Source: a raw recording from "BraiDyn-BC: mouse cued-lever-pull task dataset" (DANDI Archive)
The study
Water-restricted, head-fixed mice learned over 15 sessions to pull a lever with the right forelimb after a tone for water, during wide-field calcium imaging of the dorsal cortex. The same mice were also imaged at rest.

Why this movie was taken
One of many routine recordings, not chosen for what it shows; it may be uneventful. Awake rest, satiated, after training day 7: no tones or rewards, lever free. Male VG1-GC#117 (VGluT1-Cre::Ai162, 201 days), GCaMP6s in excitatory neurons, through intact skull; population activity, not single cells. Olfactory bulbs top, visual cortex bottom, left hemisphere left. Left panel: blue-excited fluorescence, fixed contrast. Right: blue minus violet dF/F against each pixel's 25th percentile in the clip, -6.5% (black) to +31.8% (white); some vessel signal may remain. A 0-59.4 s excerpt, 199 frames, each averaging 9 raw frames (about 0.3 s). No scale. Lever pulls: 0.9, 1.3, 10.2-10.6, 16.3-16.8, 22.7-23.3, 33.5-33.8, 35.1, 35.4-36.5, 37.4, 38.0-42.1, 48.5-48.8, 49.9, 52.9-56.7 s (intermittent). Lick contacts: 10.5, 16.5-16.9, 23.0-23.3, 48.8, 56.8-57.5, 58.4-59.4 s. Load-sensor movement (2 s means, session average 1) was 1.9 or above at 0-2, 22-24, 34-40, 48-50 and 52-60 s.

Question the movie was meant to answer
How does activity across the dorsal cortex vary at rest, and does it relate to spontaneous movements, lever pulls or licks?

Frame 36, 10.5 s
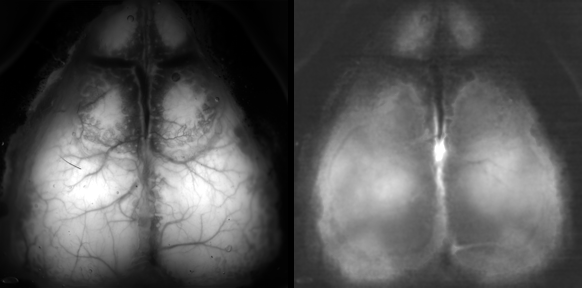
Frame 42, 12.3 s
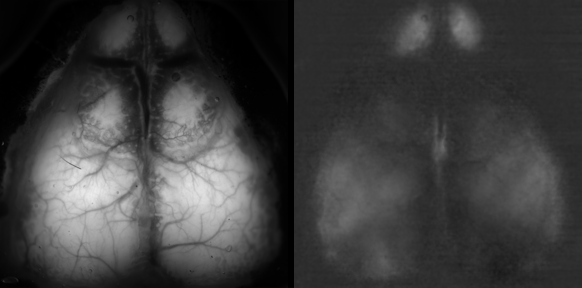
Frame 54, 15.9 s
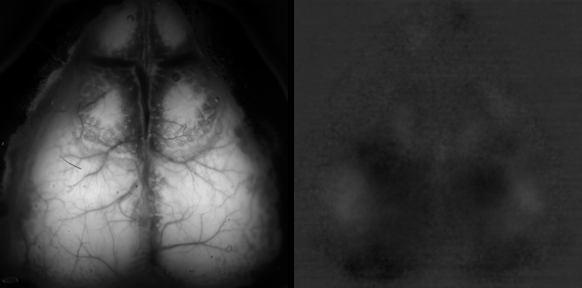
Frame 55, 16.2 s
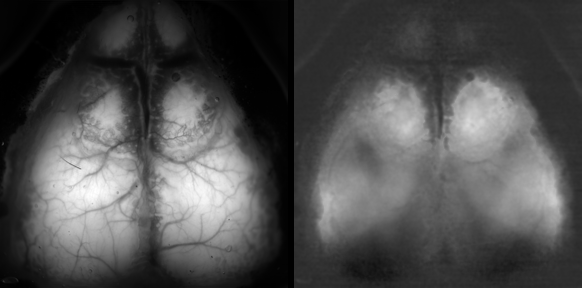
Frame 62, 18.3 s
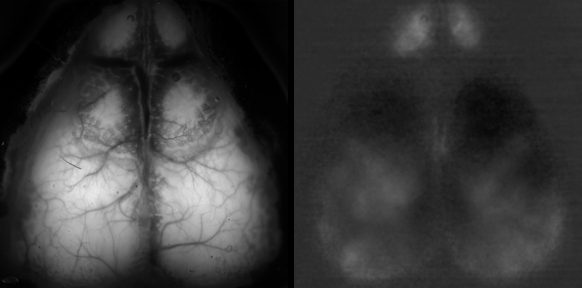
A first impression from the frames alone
Frontolateral bands precede pulls that come with licking, but not pulls without licking. Seen: bilateral frontolateral bands appear at 4.8-9.3, 14.1-15.0 and 44.4-47.7 s, and each is followed by a pull with a lick (10.2, 16.3, 48.5 s). The lick-free pulls at 33.5 and 52.9 s follow low or flat frontal cortex. The 22.7 s pull with a lick is a partial exception, since mainly right lateral parietal cortex rises first. The first pull has too little lead-in to score. Established: anterolateral motor cortex takes part in licking. Inference: a slow orofacial motor or facial state, lasting seconds, may bias whether a spontaneous pull is joined to a lick, as in the learned task. The event count is tiny and the gap between band and action varies (about 0.8 to over 1 s), so chance is a real alternative.

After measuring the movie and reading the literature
Frontal bands do not foretell licking with pulls
In one resting mouse, bright bands at the front and side of the brain came before three of four lever pulls joined by a lick, but in five other recordings only one of 13 such bands was followed by a licked pull, so the link looks like chance.

Untested: no face video and no second trained rest clip of this mouse were available. The test that could be run, whether bands forecast licked pulls elsewhere, came out against the claim: 1 of 13 bands in the other five movies, though two of those movies contain no licks.

In the discovery clip the bands are real. Both frontolateral sides rise up to 9% above baseline for one to several seconds, in quiet periods, while limb somatosensory cortex is near or below zero. The blue channel alone shows them, so blood-flow subtraction did not make them. A fixed detector finds one before three of four licked pulls and none of two lick-free pulls.

That contrast does not beat chance. Fisher p is 0.40, and since a band lies in the previous four seconds at 30% of quiet times, three of four has probability 0.08. One lick-free pull follows another by three seconds, leaving one clean control. Before the 16.3 s pull the band had faded. In favour, mean frontal minus somatosensory signal before licked pulls beats every time shift.

Elsewhere, the same mouse before training shows bands and never licks; one band precedes a lick-free pull. In the task it makes twelve licked pulls with no preceding band. A second mouse at rest has bands before both kinds of pull and before neither. A third has bands without any pull or lick. Excluding the discovery clip, a band precedes 2 of 17 licked and 2 of 18 lick-free pulls. Pooled frontolateral level before pulls does not differ (p=0.98). Its contrast with somatosensory cortex does (p=0.012), but mainly because somatosensory cortex is lower before licked pulls (p=0.016); adjusted, p=0.11.

During the pull, frontolateral level is higher when licks accompany it, by 5.2% after adjusting for somatosensory level and duration (21 against 20 pulls, p<0.001). Against a lick-specific burst, the adjusted jump at onset does not differ (p=0.20), and naive lick-free pulls can also be strong. This is an ordinary expectation: premotor neurons respond to licking, pulling or both (PMC10255067).

I infer that the bands are a recurrent resting pattern in these three mice, perhaps tied to small facial movements, and that their order before licked pulls is coincidence or a shared link to quiet gaps. Averaging and baselining cannot make the bands, but the one-minute excerpt could easily make the association. Seconds-long activity before self-initiated pulls is already published (PMC9671502). A rest-only link after training stays possible at about 4%.

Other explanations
1. Slow orofacial state biases pull plus lick, at rest after training: about 4%. For: main counts; mean FL-S1 beats all shifts. Against: forward 1/6 in the other two trained rest clips, from two other mice (rec_16130684 1/4, rec_16130941 0/2, the latter without licks); pre-FL excluding main reverses (-1.6, p=0.049).
2. Bands are covert whisking or jaw movement that misses the spout: about 40% as the content of the bands, compatible with the best explanation; untested.
3. Blood-flow, motion or processing artefact: about 3%. Slight edge texture suggests a little motion in rec_16130717, not in main band frames.
4. Frontal signal during licked pulls reflects vigour, not licking: about 30%; S1 and duration adjustment does not remove it, but force and face were not measured.

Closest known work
Nearest: PMC9671502 (passages opened). Wide-field imaging in mice; self-initiated rewarded lever pulls, and licks, decodable seconds ahead, limb somatosensory cortex most informative. Same: seconds-long activity before self-initiated pulls. Differs: rewarded task, far more events; no licked against lick-free split in the passages read. Left as new: only that split at rest, and it is not supported here.
PMC10255067 (passages opened): ALM units respond to spontaneous licking, pulling or both. Differs: single units, near movement.
PMC12307678 (passages opened): source.
PMC8285666, PMC7332290 (abstracts only): wide-field signals around licking.

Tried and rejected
FL windows -4 to -1, -3 to -0.3, -1.2 to -0.3 s: no consistent lick effect. Detector thresholds 1-4%: main count unchanged, elsewhere at most one extra event per cell. S1 adjustment.
Could processing produce it? Each frame averages 9 raw frames (0.3 s), which blurs onset times but cannot make bands of 1-3 s; the 16.2 s frame straddles its pull and was kept out of pre-pull scores. The baseline is each pixel's 25th percentile of the clip, so absolute level is clip-dependent and thresholds are not strictly equal across movies. The one-minute excerpt is the main weakness: 4 against 2 pulls. ROIs were registered only within the same mouse and used unshifted in the others. 8-bit display and 1 px smoothing are harmless for ROI means. Lick-free pulls are scarce except in rec_16130709 (12), a task clip.

